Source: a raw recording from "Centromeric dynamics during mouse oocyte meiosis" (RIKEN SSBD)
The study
A collection of confocal time-lapses of mouse oocytes in meiosis, concerning SUMO, PIAS ligases, Sgo2 and PP2A at centromeres, and centromeric cohesion. Other films in the set show oocytes expressing mNeonGreen-PIAS1-CENP-C or a dominant-negative PIAS1 (C350S).

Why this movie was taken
It is one of several recordings of oocytes expressing mNeonGreen-CENP-C, without PIAS1 fused to it. They probably serve as the comparison for the PIAS1 films, but the record does not say so. Green is the CENP-C fusion (CENP-C is a centromere protein); magenta is H2B-mCherry, marking chromosomes. Single fluorescence panel, no transmitted light. Each frame is a maximum projection of 10 planes 2.7 µm apart, so depth is lost and objects can overlap. 40 frames about 20.1 min apart, 0 to 782.2 min; 0.068 µm per pixel, 30 µm field. Time zero is the start of the file; the meiotic stage then is not recorded. 18 frames are missing and black. Whole-field jumps are probably re-centring. Images are smoothed, gamma 0.8, with fixed contrast per channel; bleaching is uncorrected. This recording was not selected and may be uneventful.

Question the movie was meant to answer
How do the chromosomes and the green CENP-C signal behave over time in an oocyte expressing this fusion?

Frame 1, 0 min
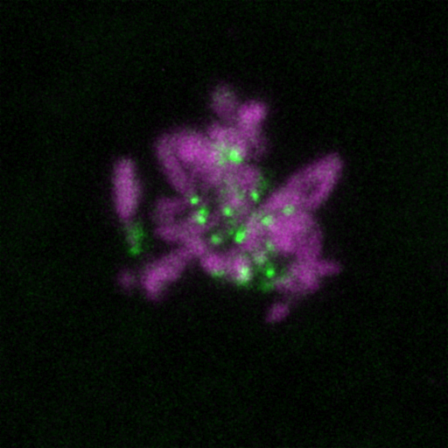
The system is the dividing chromosome set of a mouse oocyte. In meiosis I, each of the 20 bivalents holds two homologs, joined by chiasmata and by cohesin along the arms. CENP-C sits on centromeric chromatin and helps build the kinetochore, which captures spindle microtubules. Normally the two homologous kinetochores of a bivalent are pulled toward opposite poles, separase then cuts arm cohesin, and Sgo2-PP2A protects cohesin at the centromere so that sister chromatids stay together until meiosis II. The film probably provides a baseline for PIAS1 tethered to CENP-C: it asks whether the chromosomes progress and the centromeres keep their signal with CENP-C alone.

The chromosomes are already condensed but not aligned, most consistent with prometaphase I after nuclear envelope breakdown. H2B marks thick arms splayed outward from a cluster about 15 µm across, and one arm at its edge looks like an open loop, as expected for homologs linked by a distal chiasma. CENP-C is concentrated in discrete foci, mostly toward the interior, an arrangement resembling the early belt around a forming spindle, which is not labelled here. One chromosome lies apart, with CENP-C at one tip, fitting the telocentric mouse chromosome. Overlap in the projection prevents counting bivalents or pairing their centromeres.

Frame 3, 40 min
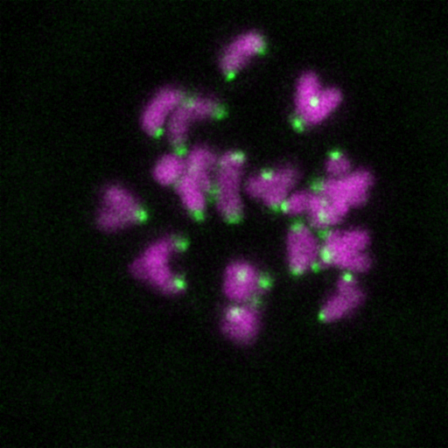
The clustered chromosomes have separated into individual bivalents, and the oocyte is still in prometaphase I. Within 40 min, the H2B-marked mass has opened into compact rods, Vs and rounded bodies spread across roughly 20 µm, with thicker, shorter arms. Condensin-driven compaction probably shortened them, while a growing spindle and chromokinesin forces on the arms probably pushed them apart; neither is labelled.

Homologs still appear joined: several rods and curved bivalents carry CENP-C at both ends, as expected for telocentric homologs held by chiasmata, so anaphase has not begun. Orientation remains mixed. Some bivalents are extended between their two centromeres, whereas a V-shaped one has both centromeres facing inward, suggesting it is not yet under bipolar tension. No common plate has formed, although viewing angle could contribute to the scatter. CENP-C remains concentrated at chromosome ends, so the fusion stays centromeric through this reorganisation.

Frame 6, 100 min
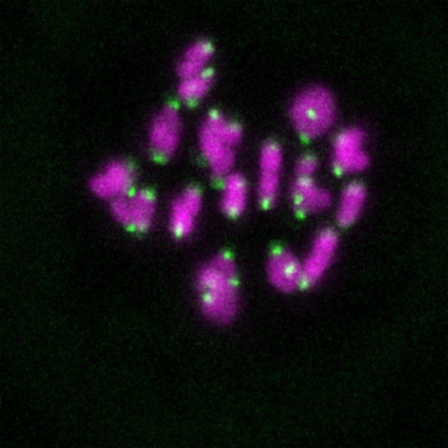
The bivalents are beginning to share an axis, which suggests that the spindle has become bipolar and more homolog pairs are being pulled toward opposite poles. At 40 min their orientations were mixed. Now many are straight, slender rods lying roughly parallel, with CENP-C at both tips, although one tip is often fainter, perhaps because it is deeper or overlapped. Kinetochore microtubules, not labelled here, are probably stretching each pair while chiasmata and arm cohesin resist.

Biorientation looks incomplete. A few bivalents remain broad or rounded, with CENP-C over the body or on one side, so they may be tilted, side-attached or not yet under tension. The rods are still staggered over about 19 µm rather than gathered at an equator, so this remains prometaphase I. In mouse oocytes, this stage typically includes hours of Aurora kinase-dependent attachment correction. The paired CENP-C ends give no sign of homolog separation, and the fusion remains centromeric as tension probably builds.

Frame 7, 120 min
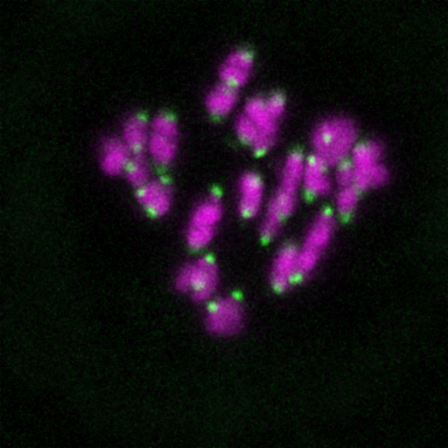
The oocyte is still in prometaphase I, with kinetochores apparently pulling harder on some bivalents while others remain unsorted. Several rods keep CENP-C at opposite ends and a similar tilt, and in one the CENP-C focus now projects beyond the main chromatin body. That is what a centromere drawn poleward by its microtubules would look like, although a tilt in depth could add to it. The longest rod-like shape, about 6 µm, carries extra CENP-C along its length, so it may be two overlapping bivalents rather than one stretched pair.

Correction is probably unfinished. The lower mass has resolved into two bodies, and the lowest is rounded, with both CENP-C foci on its inward side, suggesting it lacks bipolar tension. The bivalents have shifted relative to one another yet still span about 19 µm, so congression has made little net progress. No homologs have clearly separated.

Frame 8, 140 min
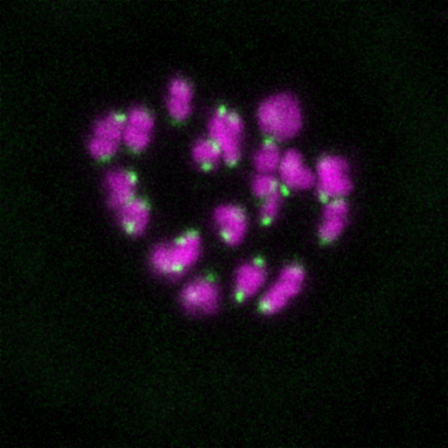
The bivalents have gathered into a looser, ring-like arrangement, and the stretch suggested at 120 min has not been held across the set. Their overall spread has shrunk from about 20 to 16-18 µm, with several bodies around a sparsely occupied interior. This resembles the prometaphase belt described in other mouse oocytes, where chromosomes surround the young spindle, but the spindle is unlabelled and the ring is irregular, with bivalents inside it.

Most bivalents now look shorter and plumper, the clearest long rod measuring about 4 µm. Kinetochores may have released microtubules during attachment correction, letting the chromatin recoil; alternatively, the spindle may have rotated, foreshortening the pairs in projection. Pull probably persists on some: one slender chromatin extension ends in a CENP-C focus, and another focus projects beyond its apparent chromosome. Many bodies still carry two CENP-C foci, often at opposite ends, so there is no sign of anaphase and the oocyte remains in prometaphase I.

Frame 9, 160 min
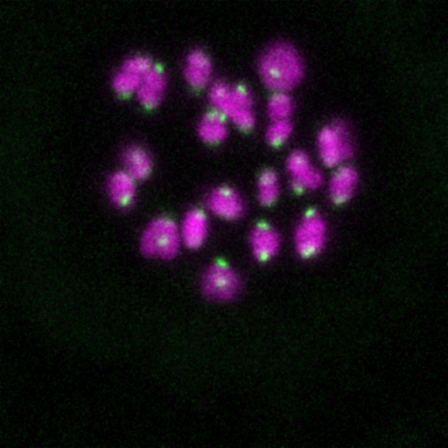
The homolog pairs keep lining up on a common axis, but they are getting shorter rather than longer, so this is renewed orientation without visible extra pull. Two neighbouring bivalents at the lower edge have swung by roughly 30-40° until their CENP-C foci lie nearly parallel, and several others share that tilt. Across the set, paired centromeres are now typically about 1.5-2.1 µm apart, down from roughly 1.6-2.6 µm at 140 min, although the pairs in those two neighbours remain wider, at about 2-2.8 µm. Microtubules are probably turning the kinetochores toward opposite poles while attachments are still being revised; a tilt of the pairs in depth could equally shorten them.

At one or two ends CENP-C looks double across the bivalent's axis, possibly two sister centromeres side by side. Other bivalents remain rounded with CENP-C over the body, so they are viewed obliquely or not bioriented. The slender extension noted at 140 min now looks like part of a separate small bivalent, which weakens it as evidence of stretching. The set still spans 17-18 µm around a sparse interior, with no plate or homolog separation: prometaphase I continues.

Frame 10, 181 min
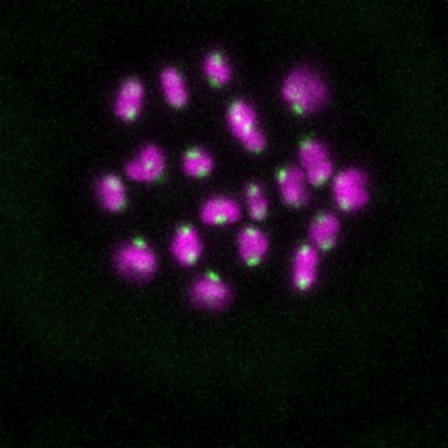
The clustered bivalents have come apart into individual ones, still in prometaphase I. I can now distinguish about 19 chromatin bodies, and the longest, with CENP-C foci along its length, may be two overlapping. That is close to the 20 bivalents expected, which supports homologs still being joined.

Many share a near-parallel orientation with CENP-C at opposite ends, so the common axis seen at 160 min has persisted, probably reflecting bipolar pull. Their clearer centromere pairs are mostly about 1.3-2.3 µm apart, no wider than at 160 min, giving no sign of increasing tension.

Alignment is still incomplete: three rounded bivalents at the periphery now show CENP-C mainly on their inward side, as if kinetochores face the spindle while arms are pushed outward, though a second centromere could be hidden by depth. Another lies crosswise with CENP-C on its flank. Bivalents now occupy more of the formerly sparse interior, weakening the ring or belt interpretation, yet the set still spans about 18 µm without an equatorial plate.

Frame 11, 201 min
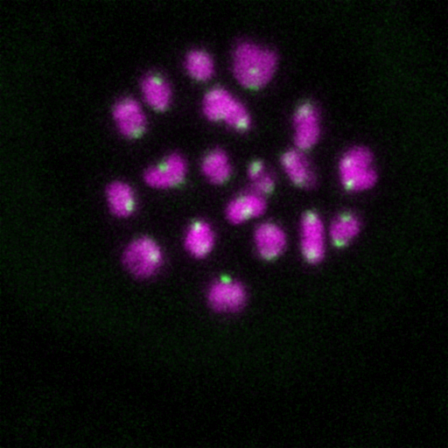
The bivalents have turned partly as a set, so a shared framework, probably the unlabelled spindle, may be carrying them, although rotation of the whole oocyte could do the same. Around the cluster most moved in the same rotational sense, by roughly 10°, while some individual bivalents turned the opposite way, as expected if kinetochores are also still adjusting their own attachments.

One slender rod has moved inward past its neighbour, and its CENP-C foci are now about 2.7 µm apart, up from 2.3 µm, suggesting local pull. The small central bivalent shows no such gain. Three rounded peripheral bivalents still carry their visible CENP-C toward the cluster interior; the uppermost now shows two foci there, supporting a lack of bipolar tension.

The crosswise bivalent I read as misaligned now appears to have CENP-C on both flanks, so it may be bioriented with its arms extending sideways. The same 19 bodies still span about 18 µm without a plate: prometaphase I continues.

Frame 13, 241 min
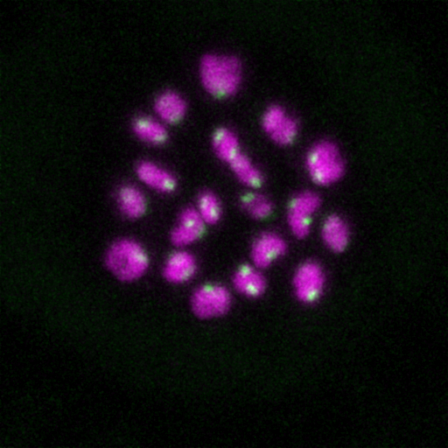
The homolog pairs are swinging together, and their arrangement now suggests we may be looking obliquely toward a spindle pole. Many CENP-C pairs share one diagonal, swung roughly 20-40° from their mostly upright alignment at 201 min. The bivalents' places around the cluster did not follow: that pattern turned only about 10° or so, and the opposite way. A tilting spindle axis therefore fits better than the whole set turning like a wheel. Pairs are only about 1.0-1.6 µm apart, and the slender 2.7 µm pair has no obvious counterpart, as foreshortening would predict; eased tension remains possible. In a sibling oocyte whose metaphase I spindle lay side-on, paired centromeres were typically about 3 µm apart.

Four large, rounded bivalents sit at the rim with CENP-C facing inward, and a small one lies near the middle. In other cells, an end-on chromosome plate often looks like this, with big chromosomes and their arms outermost. My earlier readings of absent plate and missing bipolar tension are therefore insecure; depth data would be needed to distinguish late prometaphase from metaphase I.

The long rod carries three CENP-C foci and changes thickness midway, so it is probably two bivalents end to end. Counting it as two gives 20, with no sign of homolog separation.

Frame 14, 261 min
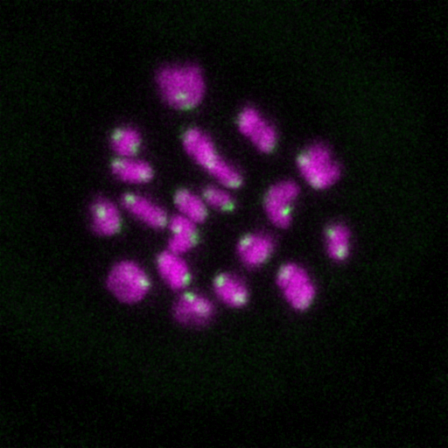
The homolog pairs are now showing more of their length while keeping a common axis, so most are probably bioriented. Centromere spacing has risen across the set, from about 1.3 to 1.7 µm in a typical pair and to 2-2.9 µm in the longest, and no clearly followed pair has narrowed. Several plump bodies now read as rods with CENP-C at both ends, including the one beside the small central bivalent. A change shared by nearly every pair is what a spindle tilting back toward the image plane would give, and it explains this better than many kinetochores pulling harder at once, though some added tension remains possible. It also supports foreshortening at 241 min.

Rounded rim bivalents at the top, right and bottom now show two CENP-C foci on their inward side, and those foci lie roughly along the shared diagonal. This weakens my earlier reading that they lacked bipolar tension: their kinetochores may be bioriented while their arms project outward. The set still spans about 17-18 µm in 19 bodies, or 20 counting the long rod as two. No homologs have separated, and this remains late prometaphase or metaphase I.

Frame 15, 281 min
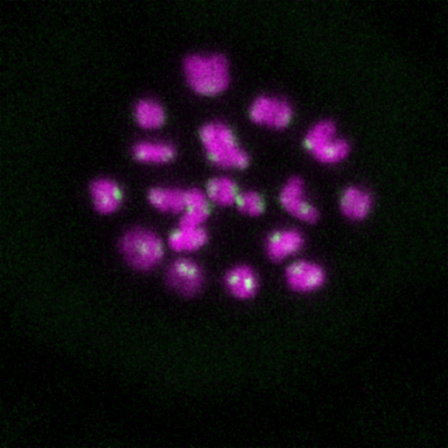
The homolog pairs are swinging together and again look shorter, most simply because the spindle axis is tilting back toward the line of sight. Many CENP-C pairs have turned by roughly 30° from the shared diagonal toward a crosswise axis, and clear examples in the upper and lower cluster have narrowed from about 1.7-2.5 µm to 1.0-1.7 µm. The bivalents have largely kept their neighbours and their places around the cluster, which strengthens the case for an oblique, near end-on view of a chromosome plate, where a small spindle tilt can strongly change the pairs' apparent direction. Relaxed tension is less likely, since one slender pair remains about 1.8 µm apart.

The long rod has become a broad body with three clear CENP-C foci and perhaps a fourth, supporting two overlapping bivalents and a count of 20. Two bivalents on the far side from the slender rods now look bent, perhaps exposing arms around a chiasma. No homologs have separated, so late prometaphase or metaphase I continues.

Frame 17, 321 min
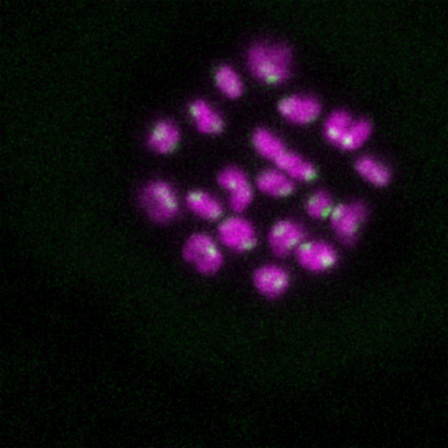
The homolog pairs remain joined and keep turning on a shared axis, so the spindle, unlabelled here, probably still holds most of them bioriented. Many CENP-C pairs have swung about 20-30° from the crosswise direction back to a common diagonal, and the set as a whole appears to have turned in the same sense by perhaps 10-20°. Much of this swing may therefore be the plate rotating as a unit, with a change in spindle tilt accounting for the rest. Pairs remain mostly about 1.1-1.6 µm apart, so there is no sign of stronger pull.

Bivalents that overlapped near the middle now stand apart, and the broad body has resolved into a slender line about 5 µm long, again fitting two bivalents end to end and a total of 20. At the rim, a V-shaped bivalent keeps two CENP-C foci inward along the diagonal while its arms splay outward, which supports biorientation with arms beyond a chiasma projecting sideways. The set still spans about 17 µm; late prometaphase or metaphase I continues.

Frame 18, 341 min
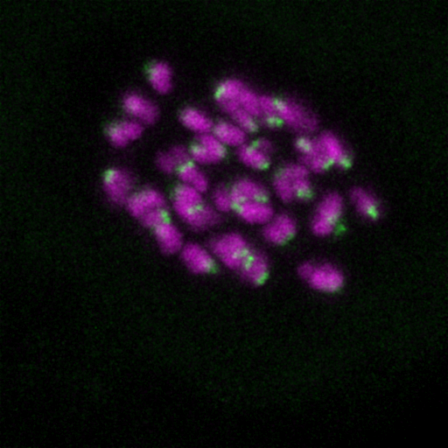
The oocyte has probably entered anaphase I: the homologs appear to have come apart within this 20-minute gap. At 321 min there were 19 chromatin bodies. I now count roughly 28-30, many slimmer, with overlap hiding others, moving from 20 bivalents toward 40 separate homologs. Many carry CENP-C at only one visible end. Along one side of the set those ends mostly point outward one way, and on the opposite side the other way, along the former shared diagonal, as if centromeres were leading each homolog poleward. The set has widened only to about 18-20 µm, so the two groups probably still overlap in this oblique view.

Separase has presumably cut arm cohesin, releasing the chiasmata. Several CENP-C signals are now close doublets about 0.5 µm apart, probably sister centromeres beginning to resolve while still held together. In mouse oocytes, cohesin around the centromere is protected through anaphase I, while the Rec8 between sister kinetochores is lost from anaphase I onward, which frees them to face opposite poles in meiosis II (PMC8629431). The 321 min frame was therefore probably metaphase I, rather than late prometaphase.

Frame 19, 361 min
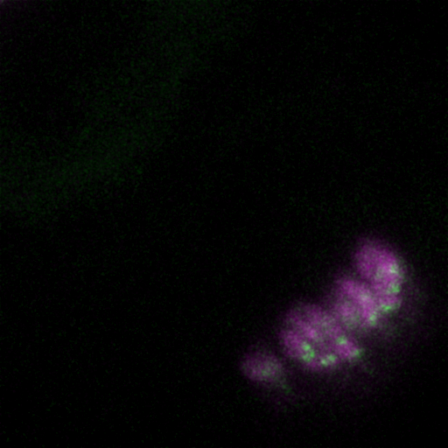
Anaphase I has run far within this 20-minute gap, supporting the 341 min reading. One chromosome group now forms a curved, compact band about 13 µm long and 4-6 µm wide, with most clear CENP-C foci on its outer, convex side and chromatin trailing toward the now-empty middle of the field. That is the arrangement expected when kinetochores lead homologs toward a pole and the released arms follow, with anaphase B spindle elongation probably adding distance.

The CENP-C fusion has also changed its distribution. Besides the foci, it now covers the chromatin diffusely, at roughly five times its 341 min level relative to H2B. Two sibling oocytes show the same spread in anaphase I, so it is not peculiar to this cell. Probably the fall in Cdk1 activity lets the fusion bind chromatin outside the centromere, though crowding of foci may add to it and nothing here reports the kinase.

A trace of H2B at the opposite corner may be the sister group, which would put the two about 30 µm apart, but it is too cut off to confirm. The visible group lies in cytoplasm with much less fusion background than that near the opposite corner, so it may be bound for the polar body. Individual chromosomes have merged into lobes, through crowding and perhaps late-anaphase compaction. Some CENP-C foci remain close doublets, consistent with sister centromeres staying paired.

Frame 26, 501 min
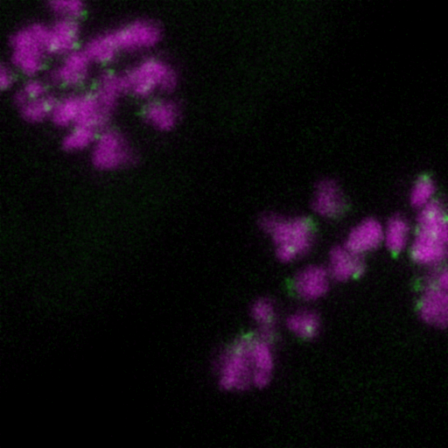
The oocyte has divided, and both daughter sets have since broken up into individual chromosomes, as expected of chromatin entering a meiosis II-like state. By about 400 min anaphase had produced two compact bands at least 33 µm apart, each with CENP-C on its outer, poleward side, which supports reading the faint H2B at 361 min as the sister group. From 381 min a dark gap separated two bodies of cytoplasm, one brighter in background signal and with a broad edge, the other dimmer. This is probably first polar body extrusion. In a sibling oocyte seen in transmitted light, the polar body is likewise the dimmer compartment.

The CENP-C fusion coated the whole chromatin most strongly at 381-401 min, then largely withdrew to centromeric foci by 421 min. The spread was thus confined to late anaphase and telophase I, probably the window of low Cdk1 activity, and ended as Cdk1 presumably rose again.

During the following unrecorded 80 min the chromosomes individualised but stayed condensed. The set in the brighter, presumably egg, compartment forms a rosette about 12 µm across with CENP-C mostly toward its interior. The set in the probable polar body is scattered without a plate. One body there has two parallel arms meeting near a shared CENP-C signal, probably a dyad whose sisters remain joined at the centromere. CENP-C foci look dimmer than at about 400 min, but H2B has dimmed roughly twofold too, so this is not specific loss.

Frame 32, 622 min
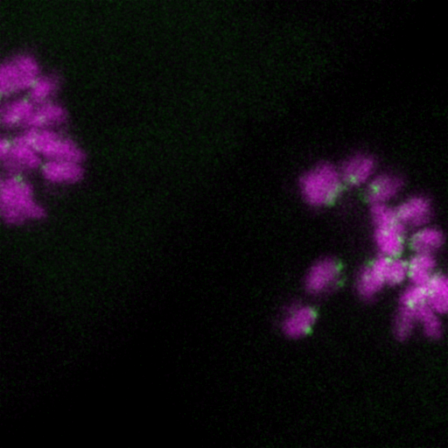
The set that lay scattered at 501 min has organised around a shared centre, so microtubules, unlabelled here, have probably captured its kinetochores. It lies in the dimmer compartment, whose rounded edge faces the brighter cytoplasm across a gap, so these are probably the polar body's chromosomes rather than the egg's. By 582 min they formed an open rosette with CENP-C mostly inward and arms outward, as around a single pole or a bipolar spindle seen end-on. They have since drawn into a tighter, irregular cluster. Two outlying chromosomes still point CENP-C toward it, and no clear plate has formed, resembling prometaphase II.

Several bodies are convincing dyads. The two outliers each carry two CENP-C foci about 1.0-1.2 µm apart, wider than the 0.5 µm doublets of anaphase I, and another shows two arms diverging from a CENP-C-marked end. Sister kinetochores have probably individualised. In mouse oocytes this follows separase cleavage of centromeric Rec8 during anaphase I, while pericentromeric cohesin still joins the sisters (PMC12436617). On the outliers both foci face the cluster side by side, so they do not yet show attachment to opposite poles.

Distinct foci at 582 min argue against lasting CENP-C loss after the dimmer 501 min frame. The other set, in the presumed egg, is condensed but too cut off to stage.

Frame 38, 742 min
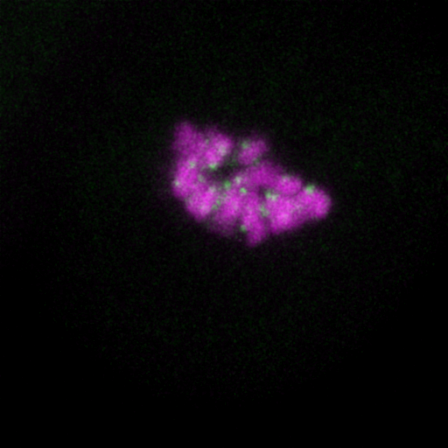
The chromosomes now in view are gathered into one compact group, which suggests congression toward a plate seen obliquely, but they are probably in the first polar body rather than the egg. They sit within a small rounded cell about 26 µm across whose cytoplasm is dim, with brighter cytoplasm, presumably the egg, just beyond its edge. The dim compartment beside brighter cytoplasm held the scattered set with two outlying dyads at 622 min, so this is most likely the same set after re-centring, and microtubules, unlabelled here, have probably drawn the outliers in. The egg's own chromosomes are out of view.

The chromosomes form a band about 11 µm long with no stray dyads. Most distinct CENP-C foci lie within it, several around a small chromatin-free gap, while arms project outward, as expected for a tilted plate or ring with telocentric centromeres inward. Some neighbouring foci are about 1 µm apart and could be sister kinetochores, though crowding makes pairing uncertain. Polar body chromosomes can thus keep enough spindle function to congress, at least in this cell. The group has not split in two, so there is no sign of a second division here. CENP-C is still centromeric, with somewhat more diffuse signal over the chromatin than at 622 min, to which crowding probably contributes.

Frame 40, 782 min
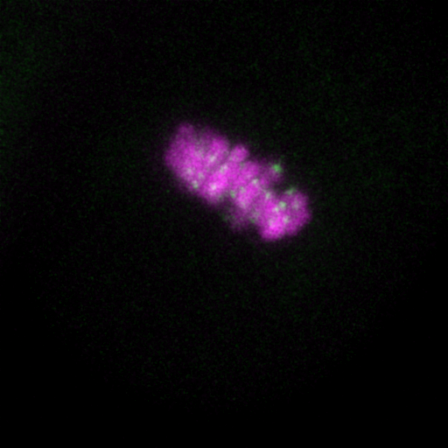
The chromosomes in the probable polar body now form a straight, compact band, like a metaphase II plate seen closer to edge-on. The band is still about 11 µm long but has narrowed from roughly 6-7 to 4-5 µm, and the chromatin-free gap has closed. A turning spindle, unlabelled here, could produce this by tilting the ring inferred at 742 min, although kinetochore microtubules may also have drawn the dyads into better alignment. The band again lies in a rounded, dim cell about 26 µm across, with brighter cytoplasm beside it.

Several chromosome arms lie side by side across the band, with most CENP-C foci inside it rather than leading chromatin on two outer faces. The chromosomes show no split into two sets, so anaphase II has not visibly begun. One bright CENP-C focus projects from one face with faint chromatin behind it, perhaps a centromere pulled poleward or a slightly misaligned dyad.

The film ends with homologs separated and CENP-C still centromeric. Sister cohesion appears largely retained in this set, but crowding could hide a few separated sisters. The plate implies that a bipolar spindle can form here. It does not show whether the egg itself reached metaphase II arrest, because the egg's chromosomes are not in view.

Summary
In a mouse oocyte, kinetochores built on CENP-C chromatin let spindle microtubules pull homologs apart in meiosis I, while protected pericentromeric cohesin keeps sisters joined until meiosis II. At 0 min the chromosomes were condensed and clustered. By 40 min they had opened into bivalents, many with CENP-C at both ends, and by 181-241 min the count was close to the expected 20. From 100 to 321 min the pairs repeatedly turned onto shared axes, probably because an unlabelled, tilting spindle held most of them bioriented. Homologs separated between 321 and 341 min. By 361 min CENP-C led one compact chromosome group poleward, and by about 400 min two groups lay at least 33 µm apart. As they separated, the fusion also spread over the whole chromatin (361-401 min), then largely withdrew to foci by 421 min. From 381 min a gap divided brighter from dimmer cytoplasm, probably the egg and its first polar body. By 501 min both sets had individualised without visibly decondensing in the recorded frames. The set in the dimmer compartment showed likely dyads at 622 min. A compact plate-like band at 742-782 min, in a rounded dim cell about 26 µm across, is most likely the same set. The film therefore probably ends on the polar body's chromosomes, not the egg's.

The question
The movie answers it partly. This oocyte completed homolog separation with the fusion expressed, and one daughter set, probably in the polar body, formed a metaphase II-like plate. The egg's own set was last seen, cut off and condensed, at 622 min, so its arrival at metaphase II is not recorded. CENP-C kept centromeric foci throughout: paired on bivalents (261 min), on the leading side in anaphase (361 min) and within the final plate (782 min). It was not confined to them, since diffuse signal over chromatin rose about five- to eightfold relative to H2B at 361-401 min. The 321-341 min frames show homolog separation; 622 min supports retained sister cohesion. Lasting CENP-C loss was not evident, but bleaching, depth and crowding prevent firm quantification. One cell without uninjected controls or a comparison with PIAS1 films cannot show that the fusion is harmless or what PIAS1 changes.

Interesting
First, the CENP-C fusion coated chromatin transiently from late anaphase to telophase I, and two sibling oocytes expressing it did the same at that stage. Low Cdk1 activity may let it bind outside centromeres, or overexpression may exaggerate a small pool. The change is fairly certain, the cause is not; endogenously tagged CENP-C with a Cdk1 reporter, and Cdk1 inhibition in metaphase I, would test it.

Second, between 201 and 281 min the pairs changed direction by 20-40° while the bivalents' places around the cluster barely turned or turned the other way, and spacing changed across most of the set together. This fits a tilting, size-sorted plate seen near end-on; a sibling viewed side-on shows pairs about 3 µm apart, against 1.2-1.7 µm here. I am moderately confident; labelled tubulin with finer z-sections would separate tilt from tension.

Third, the set in the probable polar body individualised, showed dyads whose CENP-C foci had widened from about 0.5 to 1.0-1.2 µm, and then formed a plate. Separase-dependent individualisation of sister kinetochores in anaphase I is known in mouse oocytes (PMC12436617), and here it appears to have carried over to chromosomes discarded from the egg. The compartment identity rests on faint cytoplasmic background and a sibling's transmitted light, so confidence is moderate. Membrane and tubulin markers with a Cdk1 reporter would compare the two compartments.

